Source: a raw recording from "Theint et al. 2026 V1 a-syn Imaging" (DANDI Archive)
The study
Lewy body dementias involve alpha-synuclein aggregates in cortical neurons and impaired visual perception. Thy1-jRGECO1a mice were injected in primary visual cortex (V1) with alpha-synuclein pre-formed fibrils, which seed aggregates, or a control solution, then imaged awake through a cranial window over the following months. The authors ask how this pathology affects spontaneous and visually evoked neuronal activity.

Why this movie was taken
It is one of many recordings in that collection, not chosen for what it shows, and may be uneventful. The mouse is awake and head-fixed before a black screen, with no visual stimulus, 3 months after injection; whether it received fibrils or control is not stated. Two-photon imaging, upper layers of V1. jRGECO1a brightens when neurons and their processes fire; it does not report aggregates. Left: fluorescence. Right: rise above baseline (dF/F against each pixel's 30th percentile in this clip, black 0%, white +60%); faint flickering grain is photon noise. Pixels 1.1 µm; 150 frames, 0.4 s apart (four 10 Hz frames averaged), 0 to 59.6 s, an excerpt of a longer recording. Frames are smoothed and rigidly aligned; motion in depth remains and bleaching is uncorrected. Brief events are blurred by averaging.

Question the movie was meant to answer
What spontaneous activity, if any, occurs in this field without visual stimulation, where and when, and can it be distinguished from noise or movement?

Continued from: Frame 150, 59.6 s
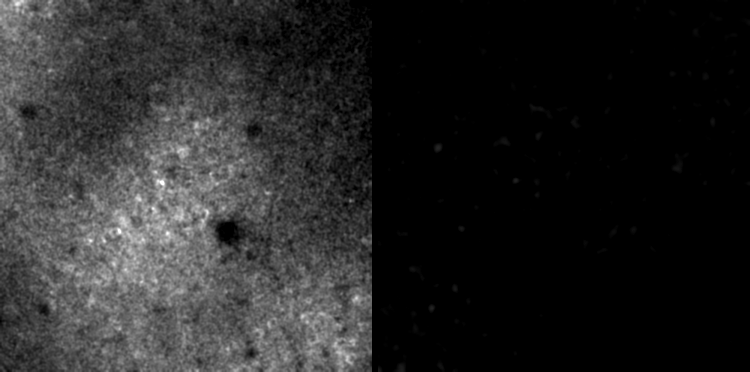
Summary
Pyramidal neurons in V1 fire without a stimulus, driven by recurrent, thalamic and arousal-related input. Spikes admit calcium, jRGECO1a brightens, and pumps and buffers then clear the calcium; in Thy1-jRGECO1a mice the signal halves in about 110-180 ms (PMC6181368), so short bursts may fill little more than one frame. Here single cells or thick processes fire sparsely. The most sustained example, near the lower edge, climbs from 18.8 s, stays near 40% until 20.4 s and is gone by 21.2 s. Others rise and fade in place at 3.2-4.0 s, 7.2-8.4 s, 17.2-18.0 s, 23.2-24.8 s and 35.6-36.4 s, and the strongest single-frame rise, about 80%, is beside the large vessel at 14.8 s. Several sites repeat: the lower-edge cell was already active at 4.8, 7.2, 14.0 and 16.8 s, and a cell between the vessel and the lower corner at 1.2, 7.2-8.4, 28.8, 30.0-30.4 and 33.2 s.

The neuropil also brightens across the field, notably at 1.2-2.0, 12.4, 14.0-16.0, 22.4, 23.2, 30.4, 32.8, 35.6, 39.2, 47.2 and 57.6 s, alternating with lulls. Some lifts fall mostly within one 0.4 s step, others over more than a second. The clip ends in a deep lull, slightly deepened by bleaching.

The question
The movie answers this largely. Sparse spontaneous activity occurs at scattered sites and irregular times. It is distinguishable from noise: large confined excursions are almost always upward, many last two or more frames, some fade independently of their neuropil, and several recur at the same place. Single-frame rises, such as those at 14.8 and 53.6 s, exceed noise, but individually could be structures crossing the plane.

The field-wide lifts far exceed photon noise and are probably mostly shared neuropil activity. Vessel size does not follow them, the fine structure of the tissue stays about as well matched to the rest of the clip as in lulls, and the bright puncta keep the same contrast while their surroundings brighten by about a fifth. That argues against a simple change in illumination and against a large depth shift. In another recording of this mouse viewing gratings, the field brightness followed the 4 s stimulus cycle and its lifts fell about as fast. A small contribution from movement cannot be excluded, especially at 22.4 and 57.6 s. The movie cannot show any effect of fibrils.

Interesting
1. A small cluster of bright puncta above the large vessel is recognisable throughout, and its contrast is the same in lifts and lulls. This fits indicator trapped in lysosomes, known in jRGECO1a neurons and Thy1 lines, where puncta are bright but respond less (PMC4846379, PMC6181368); strongly labelled inactive processes are the alternative. Persistence is sure, identity a fair guess. LAMP1 staining of the same tissue would test it.

2. The neuropil often switches from its floor to a field-wide rise in one step. Arousal or a small body movement could bring real input together with slight brain displacement. I am confident of the swings and fairly confident that calcium contributes most, but not of the trigger. Pupil and running records, plus a calcium-insensitive reference label or fast volumetric imaging, would separate them.

3. A ring-shaped soma near the lower corner brightens at 6.4, 24.4-24.8, 36.0 and 51.6-52.0 s, and its outline remains recognisable between. It is probably one pyramidal cell firing repeatedly, though focus may sharpen it at times. Confidence is moderate. A longer recording with a reference label would show whether such cells form a small, repeatedly active group.

